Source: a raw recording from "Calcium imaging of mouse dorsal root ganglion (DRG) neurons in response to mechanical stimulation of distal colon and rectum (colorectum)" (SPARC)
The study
The authors image dorsal root ganglia (DRG) ex vivo, still connected to the mouse colorectum, to characterise how colorectal sensory neurons respond to mechanical and chemical stimuli and where these neurons lie.

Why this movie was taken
It is one of many recordings across ganglia and mice, in which mechanical stimuli were applied before chemicals. This is the L2 DRG of a male, 25.8 weeks, saline group. The file name suggests graded colorectal distension (15 to 60 mmHg), but this is not certain; onset times are not recorded. VGLUT2 sensory neurons express GCaMP6f (brighter when calcium rises); only a small share of a ganglion's neurons serve the colon. Widefield. Top: fluorescence as deposited, reduced in size. Bottom: the same field, aligned, showing each spot's rise over its baseline relative to its surroundings (black none, white 4%), lightly smoothed in space and time. It hides field-wide changes; focus shifts, movement or drifting debris can light it up, and rings or crescents appearing when tissue shifts are probably dust on the optics. 175 frames, 0 to about 35 s (timed from this mouse's other recordings), one kept in 12, so brief events can be missed. Scale unknown. Not chosen for its content; it may be uneventful.

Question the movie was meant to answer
Do any neurons in this ganglion change their calcium signal during the recording, and if so which, when and how?

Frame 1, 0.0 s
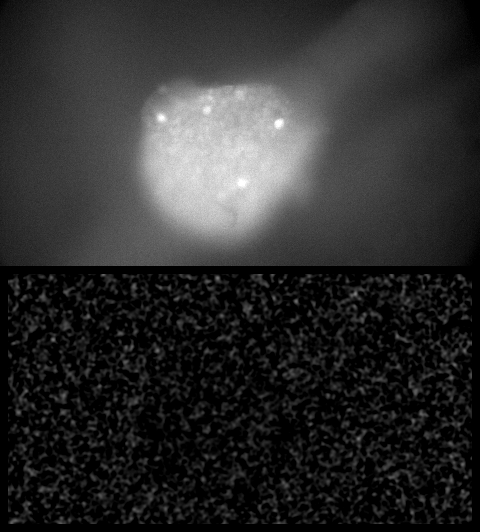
This L2 dorsal root ganglion holds the cell bodies of sensory neurons, each sending one axon branch to the periphery and another to the spinal cord. A small minority innervate the colorectum. In colon afferents generally, stretch of the gut wall opens mechanosensitive channels at the endings, and spikes travel up the axon. When they invade the soma, voltage-gated calcium channels open and GCaMP6f brightens, typically rising within a fraction of a second and decaying over about a second or more. The experiment asks which somata receive such spikes, probably during graded distension, so any response should be confined to a few scattered cells.

At the start the ganglion appears to be at rest. Its glow is the pooled GCaMP6f signal of many VGLUT2 neurons, much of it out of focus, with individual somata resolved best near one edge; the fainter bands leaving it are probably nerve or root. Four somata stand out, three near that edge and one deeper in the body. Their brightness alone does not show firing: strong expression, high resting calcium or injury during dissection could each explain it. The change map holds fine speckle everywhere, with only a very faint, broad lift over the probable nerve and the adjoining shoulder of the ganglion. Nothing in it has the size of a cell, so no neuron shows a calcium rise yet.

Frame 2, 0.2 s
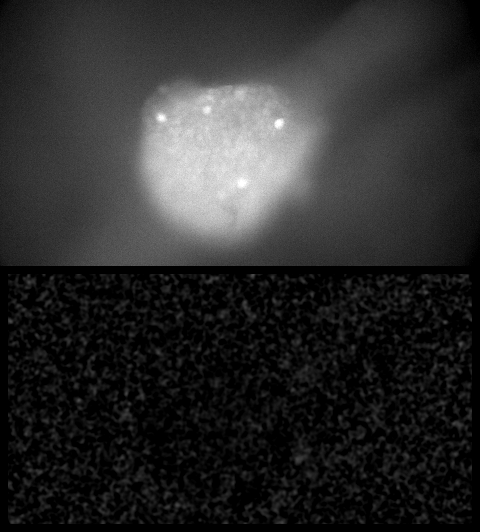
The ganglion's neurons remain at rest over this first fifth of a second. The four bright somata keep their brightness and positions, and none shows a matching spot on the change map, so their standing glow still looks like strong expression or high resting calcium rather than new firing. A burst of spikes reaching a soma could raise GCaMP6f noticeably even in this short time, so its absence suggests that no strong volley has arrived in the resolved cells. It does not exclude single spikes or activity in deeper, blurred neurons.

One faint smudge appears at the ganglion's margin, on the side of the deeper bright soma. It lies over a blurred lobe of tissue, wider than any soma, and no distinct cell body can be resolved there. A slight shift or focus change of that lobe is more likely than a neuronal response, though a blurred signal from below cannot be excluded.

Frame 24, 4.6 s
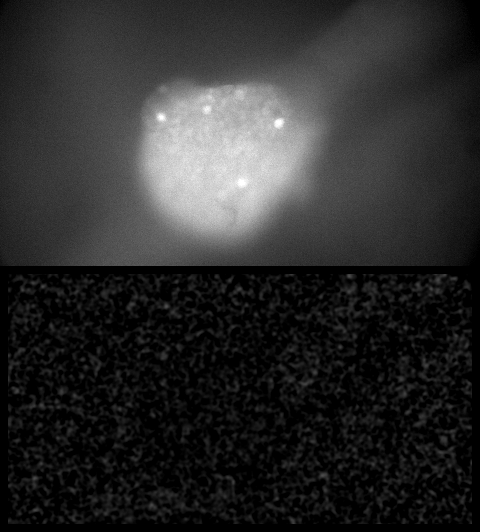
The ganglion's resolved neurons stay quiet through these 4.4 seconds, which look like a resting baseline. None of the four bright somata, nor the dimmer ones packed along the sharp edge, gains a compact spot on the change map that lasts from one sample to the next. The whole field also keeps a steady brightness, within about half a percent over the ganglion, and the tissue does not move measurably. GCaMP6f takes about a second or more to decay after a burst, so strong firing in these cells should have been caught. Single spikes or activity in blurred, deep neurons could still be missed.

The probable nerve or root and the adjoining shoulder keep a very faint, broad lift on the map throughout. It has no cell-sized core and neither grows nor pulses, so it marks a slightly brighter standing state of that tissue rather than a volley in its axons. The smudge at the margin sinks towards the speckle without becoming a cell. Nothing here suggests that a stimulus has yet reached the endings.

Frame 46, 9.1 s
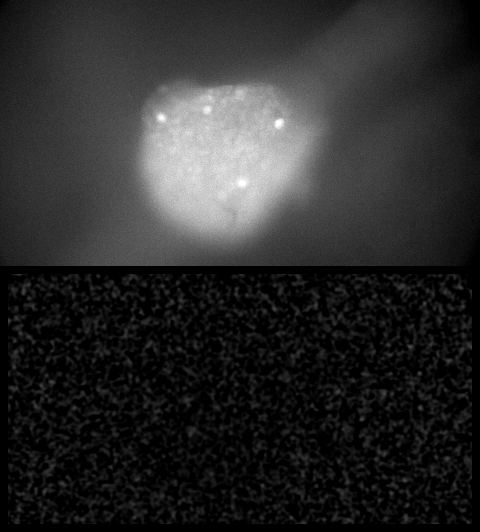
The colorectum has probably just been distended for the first time, yet the resolved neurons stay silent. At 4.8 to 5.0 s the whole field dims in one step, by about 1.2% over the ganglion and more over the probable nerve or root, and it stays dim to 9.1 s. Tissue outside the ganglion dims too, so this is a change in background light or tissue position rather than calcium falling in neurons; the ganglion shifts by less than a tenth of a soma's width. A second recording of this ganglion, also labelled as probable distension, dims within about 0.2 s of the same time. That points to a programmed stimulus rather than chance, and the published method uses computer-controlled steps of 15, 30, 45 and 60 mmHg, 5 s each (PMC6513768). A pull from the filling gut, or a change of fluid level, could alter the light; that part is a guess.

During this step none of the four bright somata, nor the dimmer cells near the sharp edge, gains a compact rise. If it was the lowest pressure, no low-threshold colon afferent is evident among the resolved cells. The faint lift over the nerve and shoulder weakens with the dimming, as expected of background light.

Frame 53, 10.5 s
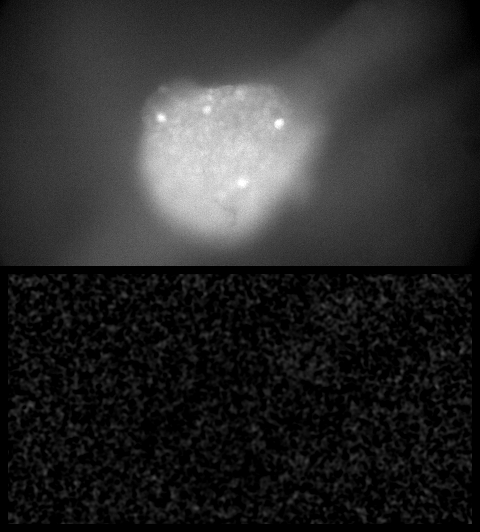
The first distension probably ends here, and its release excites none of the resolved neurons. At about 9.7 s the whole field brightens again in one step, by about 0.9% over the ganglion and more over the probable nerve or root, roughly 5 s after it dimmed. That interval matches the 5 s pressure steps published for this preparation (PMC6513768). The change map shows the recovery as a very faint, broad haze over the nerve and the adjoining shoulder, still present at 10.5 s.

The haze has no cell-sized core, and the surrounding tissue brightens with it, so it reports the background light returning towards its earlier level. Calcium entering many axons could give a diffuse nerve signal but would not brighten tissue outside the nerve and ganglion. None of the four bright somata, nor the dimmer cells along the sharp edge, gains a compact rise, so a strong burst at release is unlikely; weak firing or activity in blurred neurons could pass unseen.

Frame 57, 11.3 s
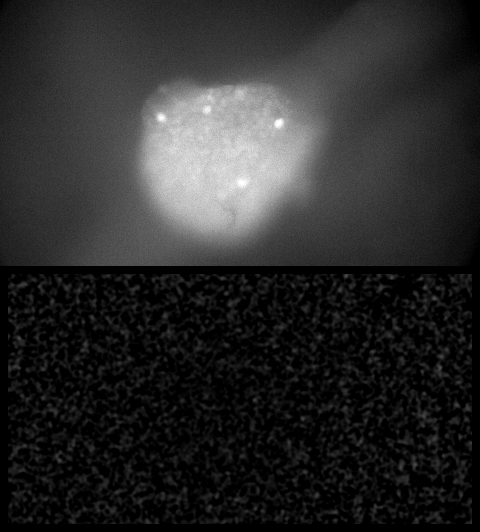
A second, probably stronger distension begins, and the neurons again give no immediate response. Between 11.1 and 11.3 s the field dims once more, already by about 1.3% over the ganglion and more over the probable nerve or root. The bright interval since the first step has lasted only about one and a half seconds. The faint haze over the nerve and shoulder sinks into the speckle at the same moment, which ties it to the background light rather than to calcium decaying in axons.

The repeat supports a timed stimulus, and the second recording of this ganglion dims here too, within about 0.2 s. If the pressures rise in order, this step would be about 30 mmHg, which is in the noxious range in the published work (PMC6513768), but the pressure was not recorded in this movie. The four bright somata keep their glow, with no compact rise in the first fraction of a second, too short a time to judge a slowly building response.

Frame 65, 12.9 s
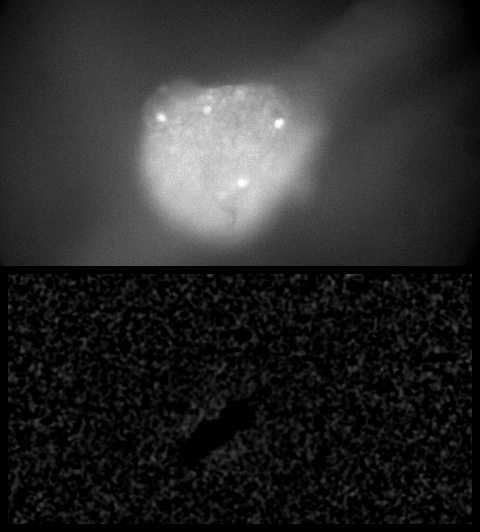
The ganglion's neurons still show no calcium response while the probable second distension is held. What crosses them is probably a piece of debris drifting in the bath. From about 11.3 s a compact dark patch, roughly three somata wide, moves from the probable nerve or root over the ganglion's shoulder and into its centre by 12.9 s, at nearly one ganglion width per second. On the change map it looks like a slanted streak, largely because the smoothing in time smears its path. Its course towards the somata might suggest a travelling nerve signal, but even slow C-fibre spikes conduct at roughly half a metre per second or more and would cross this field in milliseconds. Spikes would also raise GCaMP6f rather than dim it, so an out-of-focus object blocking light fits better.

It passes over the bright soma nearest the nerve at 12.3 s, and that cell loses up to about 10% of its light for a sample or two before recovering. The recovery is the shadow leaving, not firing. The patch enters just as the second step begins, so the stimulus may have set the bath or tissue moving, but one coincidence cannot show that.

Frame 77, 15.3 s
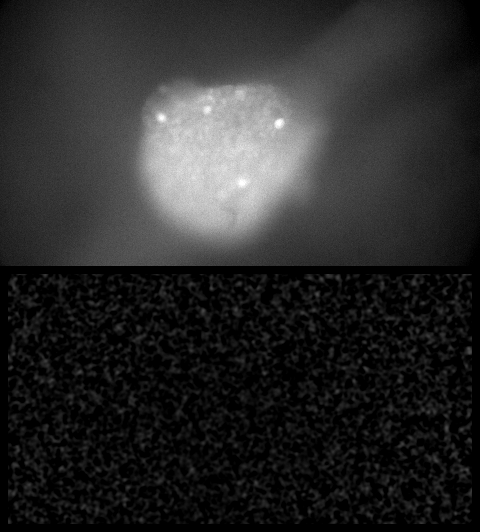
The ganglion's neurons remain quiet through the second probable distension, and the debris leaves them without any calcium change behind it. The dark patch continues on the same slanted course, across the ganglion's body by 13.3 s and fading at the margin opposite the probable nerve by about 13.7 s, and is gone by about 14.1 s. Its steady passage across cells and out of the ganglion supports an object drifting in the bath. The faint brightening that flanked it at 12.9 and 13.3 s, including over the deeper bright soma, vanished with it, so this was probably the map's comparison with darkened surroundings, not neurons firing beside its path.

From 14.1 to 15.3 s the map holds only speckle, and none of the four bright somata or the dimmer edge cells gains a lasting, compact rise. The field stays at the lower brightness it took at 11.3 s, which suggests that the pressure is still held. Local shading could have masked a weak response while the patch passed, but tonic firing during the hold should have outlasted it, so no resolved cell shows a strong sustained response at this step.

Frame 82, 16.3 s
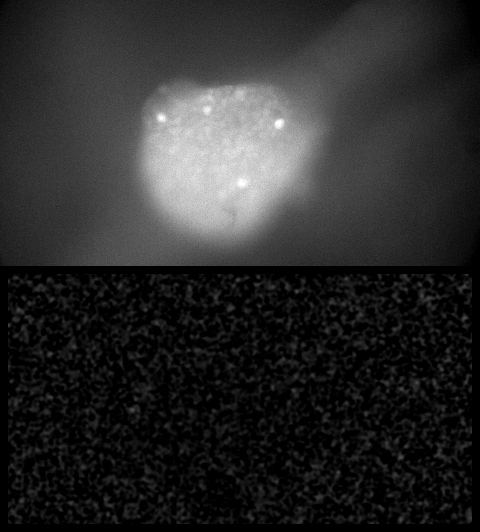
The second distension probably ends at the close of this second, and no resolved neuron reacts to it. The field holds its lower brightness to about 15.9 s, then brightens over the ganglion by nearly 1% in two samples, at 16.1 and 16.3 s, with a larger change over the probable nerve or root. The dim period has again lasted about 5 s, like the first, so a timed pressure step remains the best explanation.

None of the four bright somata, nor the dimmer cells along the sharp edge, gains a compact rise that lasts through steps of about 0.2 s. The brightening is shared with tissue outside the ganglion, so it is not a population calcium rise. A strong burst in a resolved soma should have left a GCaMP6f signal spanning several samples, so such firing is unlikely during the last part of the hold or at its release, though single spikes or activity in blurred, deeper cells remain possible. If the endings were stretched, the resolved cells probably do not serve that stretch of gut or lie below threshold.

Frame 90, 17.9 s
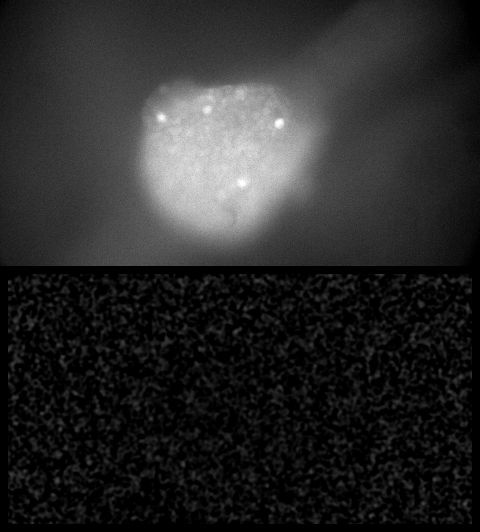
The gut probably passes from rest into a third distension here, and the neurons stay silent through both. The brighter state reached at 16.3 s lasts to 17.5 s, and the change map shows it as a faint, patchy haze over the probable nerve or root and the adjoining shoulder. At 17.7 s the field dims abruptly again, by about 1.6% over the ganglion and about 5% over the nerve, and the haze sinks into the speckle.

The bright interval is about one and a half seconds, the same as the one before the second step, and the two dimmings are about 6.5 s apart. The other distension recording of this ganglion dims here as well. Such regularity favours a programmed pressure over spontaneous gut contraction or bath flow. The haze barely exceeds the noise, has no cell-sized core and follows the light level of the whole field, so it does not indicate calcium in axons. The four bright somata keep their glow, and neither they nor the dimmer edge cells gain a compact rise at the onset.

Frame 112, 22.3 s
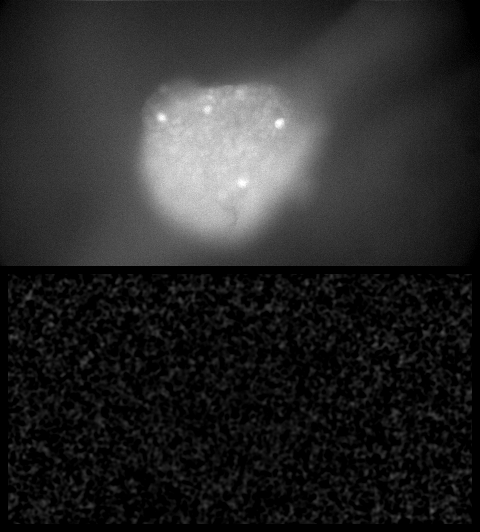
The ganglion's neurons stay silent through a probable third distension. The field keeps the lower brightness it took at 17.7 s all the way to 22.3 s, without drifting, as a held pressure would predict. None of the four bright somata, nor the dimmer cells along the sharp edge, gains a compact rise that carries over clearly from one sample to the next, about 0.7 s apart, and the four keep their glow and positions.

The soma nearest the nerve lies slightly above the speckle at times on the change map, by about 0.3% on average. Its glow above its immediate surroundings stays constant within about 2%, so the loss of background light around it is enough to explain this. If the pressures rise in order, this step would be about 45 mmHg, at which both low- and high-threshold muscular afferents respond in the published work (PMC6513768). A strong burst or strong tonic firing is therefore unlikely in the resolved cells; single spikes, weak firing or activity in deep, blurred neurons could still be missed.

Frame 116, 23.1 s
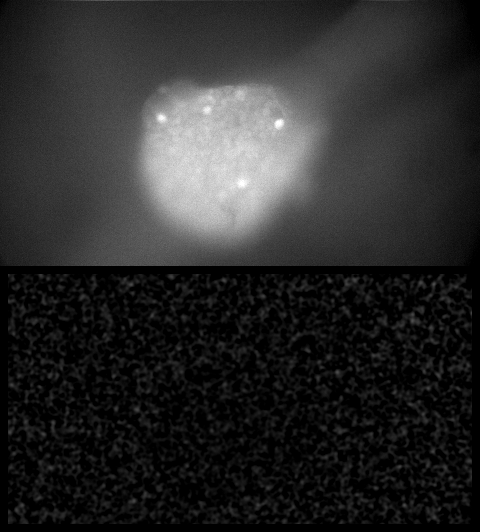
The third distension probably ends in this interval, and its release draws no calcium response from the resolved neurons. At 22.7 s the whole field brightens in one step, by about 1.5% over the ganglion and about 3% over the probable nerve or root, and stays there to 23.1 s. The dim period has lasted about 5 s, as the first two did. The rise is shared with tissue outside the ganglion, so it reports background light rather than many neurons gaining calcium at once.

The faint haze that accompanied the earlier recoveries is hardly visible this time, only a slight lift over the shoulder, because the field does not return to its starting level. Slow bleaching or an incomplete return of the tissue could each hold it down. The four bright somata keep their glow, and neither they nor the dimmer edge cells gain a compact rise in steps of about 0.2 s. A single-sample arc beyond the ganglion's shoulder outlines no soma and is not taken as a signal.

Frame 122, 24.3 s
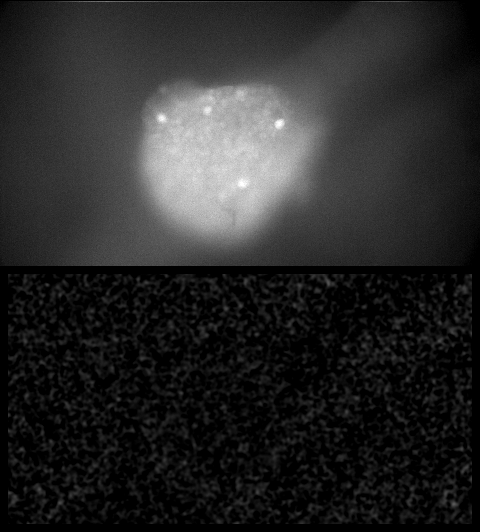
A fourth and probably strongest distension begins at the end of this interval, with no calcium response in its first samples. From 23.3 to 23.9 s the field holds its recovered brightness and the change map shows only speckle. At 24.1 to 24.3 s the field then dims by about 2.7% over the ganglion and about 9% over the probable nerve or root, the largest fall so far. The preceding bright interval lasted about one and a half seconds, as before.

The four dimmings amount to about 1.2, 1.6, 1.6 and 2.7% over the ganglion, and the nerve's dimming also grows, which fits graded pressures of 15 to 60 mmHg although no pressure is recorded here. On the map the nerve darkens relative to its flanks, and the ganglion shifts by less than a tenth of a soma's width. The change reaches tissue outside the ganglion, so background light or tissue position is its source. The four bright somata keep their glow without a strong rise, but so few samples cannot exclude a response that builds slowly.

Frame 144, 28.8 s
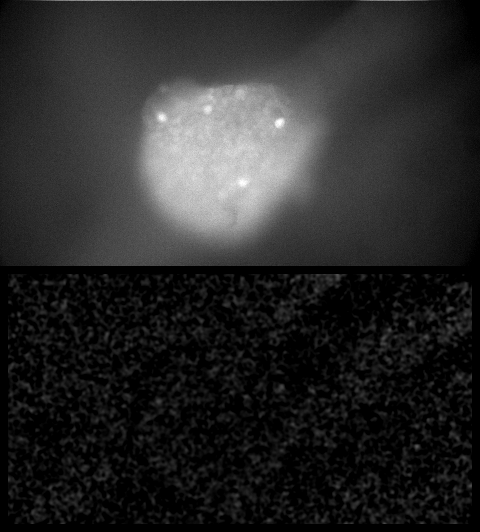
The fourth probable distension is held, and one neuron needs a careful look. The field stays at its dimmest level to 28.8 s, and the probable nerve remains dark on the change map between two faint flanking bands. From about 24.5 s a compact, faint spot lies over the bright soma nearest the nerve and recurs to 28.8 s, at only about 0.5% yet above most of the speckle. Its place on one cell and its presence throughout the hold would suit a colon afferent firing tonically.

The fluorescence argues otherwise. The soma's glow above its immediate surroundings is unchanged within about 1%; it stands out more because the haze around it has lost light, which makes a bright cell look brighter in relative terms. Its weaker lift during the previous step fits the smaller dimming then, and the other three bright somata also gain slight lifts, of 0.2 to 0.3%. Better focus is not needed either, since the outline of the cells beside it is no crisper. A very small calcium rise cannot be excluded, partly because the cell's brightest core is close to the display limit. No other cell gains a sustained rise.

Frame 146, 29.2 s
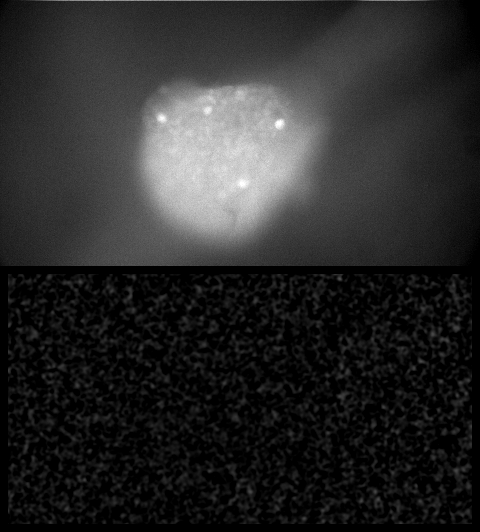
The fourth distension probably ends here, about 5 s after it began, and the release excites none of the resolved neurons. Between 29.0 and 29.2 s the field brightens abruptly, by about 2% over the ganglion and nearly 8% over the probable nerve or root, the largest recovery so far. The dark band over the nerve and its flanks dissolve into speckle, and the four bright somata move together by less than a tenth of their width.

The faint spot over the soma nearest the nerve is still visible at 29.0 s and largely gone at 29.2 s, though the cell keeps its strong glow. Calcium from tonic firing would fall after a release, but GCaMP6f usually takes longer to decay. The spot goes as fast as the light around the cell returns, which supports a change in its surroundings rather than in its calcium. Tonic firing of this neuron is therefore unlikely, although a weak signal could sink into the noise quickly.

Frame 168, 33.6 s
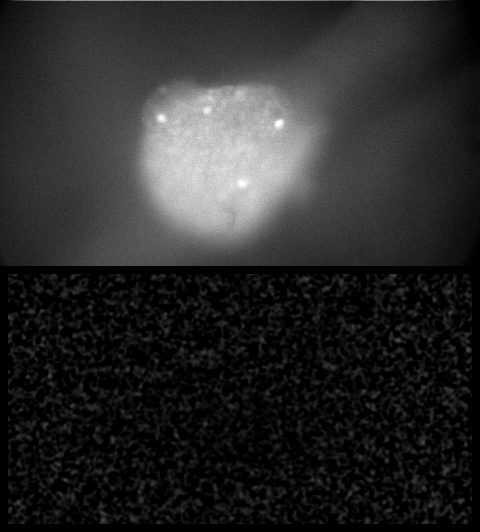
The ganglion's neurons stay quiet after the last probable distension. The field keeps its recovered brightness from 29.4 to 33.6 s, with no further dimming where a fifth step would have fallen, so the series probably had four steps. That matches the 15, 30, 45 and 60 mmHg of the published method (PMC6513768). None of the four bright somata, nor the dimmer cells along the sharp edge, gains a compact rise that carries over clearly between samples about 0.7 s apart. The soma nearest the nerve keeps at most a trace near speckle level, which fades by about 33 s.

Colon afferents can go on firing or rebound after a strong stretch, but no delayed response of that kind appears in a resolved cell. If all four pressures were applied, the silence is more informative than a resting ganglion's: the resolved somata probably do not serve the stretched colorectum. Failure of the pressure to reach the endings, weak firing, and activity in blurred or out-of-plane cells remain possible.

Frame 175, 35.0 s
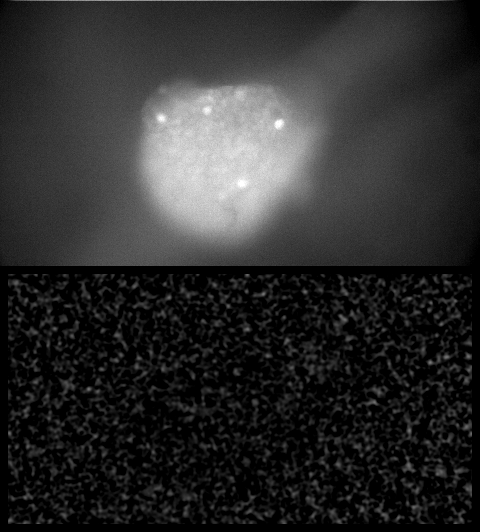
The ganglion's neurons end the recording without a convincing calcium response, while the light or position of the tissue changes once more. At 34.2 to 34.4 s the whole field brightens by about 1.8% over the ganglion and nearly 6% over the probable nerve or root, and it stays bright to 35.0 s. The change map shows this as a very faint, broad haze over the nerve and shoulder, with no cell-sized core; at 35.0 s the speckle strengthens everywhere, probably because fewer frames remain to smooth.

This rise differs from the earlier ones. No dimming came just before it, about 5 s separate it from the last recovery, and the other distension recording of this ganglion lacks it. The gut settling, or its fluid being drained, could be the cause, but the movie cannot tell. The brightening reaches tissue outside the ganglion, so it is not population firing. The four bright somata gain no lasting, compact rise. No resolved neuron convincingly changed its calcium in these 35 s, although four probable distension steps passed; weak or deep activity remains untested.

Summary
In this L2 ganglion, VGLUT2 sensory neurons report spike-driven calcium entry through GCaMP6f. In colon afferents generally, gut stretch evokes spikes that can invade the soma and brighten it for about a second or more. Here the resolved neurons stayed quiet for 35 s. Four somata glowed steadily from the first frame, which suggests strong expression or high resting calcium rather than new firing.

The stimulus probably left its mark on the tissue instead. The whole field dimmed in four steps, at about 4.8–9.7, 11.1–16.1, 17.7–22.7 and 24.1–29.1 s, each near 5 s, by about 1.2, 1.6, 1.6 and 2.7% over the ganglion and more over the probable nerve or root. Another distension recording of this ganglion dims at the same times within about 0.2 s, and a shear-flow recording shows one long step instead. The published method uses computer-controlled steps of 15, 30, 45 and 60 mmHg, 5 s each (PMC6513768). These are therefore probably the distensions, seen through background light or tissue position. Faint hazes over the nerve and shoulder were the brighter intervals before, between and after some of the steps. A compact dark patch crossed the ganglion from about 11.3 to 13.7 s, far too slowly for spikes, so it was probably drifting debris.

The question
No resolved neuron convincingly changed its calcium signal. About 60 resolvable spots were followed, and none showed a transient above about 1.2%; artificial bursts of 2% placed in the same traces were nearly always recovered. The same kind of search finds a clear single-cell transient in an L5 ganglion. The only candidate is the soma nearest the nerve, at 24.5–29.0 s. Its lift was about 0.5%, and its glow above its immediate surroundings did not change, so falling background light explains it and I would not count it. If the four steps were distensions, these cells probably do not serve the stretched gut, but the timing is inferred, not recorded. Single spikes, brief events between samples, rises below 1–2% and activity in blurred or out-of-plane cells could be missed.

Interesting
1. Four scattered somata shine steadily above their neighbours, through all four probable distensions. They could express more GCaMP6f, hold high resting calcium or be injured; the brightness is certain, the cause is not. A calcium-insensitive excitation wavelength, a viability dye and a depolarising potassium challenge would help separate these.

2. The light of the whole field follows a repeated 5 s pattern, and its largest fall comes last. I am fairly confident that this marks the pressure steps, but not how: the gut may pull on nerve and ganglion, or its filling may change fluid level or scattered light. Recording colonic pressure with the light, and distending with the nerve slackened or cut, would test this. If confirmed, the dimming could serve as a clock for recordings without onset times.

3. The soma nearest the nerve shows how background can imitate a graded response. As the surrounding haze dims with each stronger step, this bright cell stands out more, as a pressure-coding neuron would. I am fairly confident that it is not calcium, though part of its core is near the display limit. Subtracting local background before dividing by baseline, on unclipped raw data, would settle it.

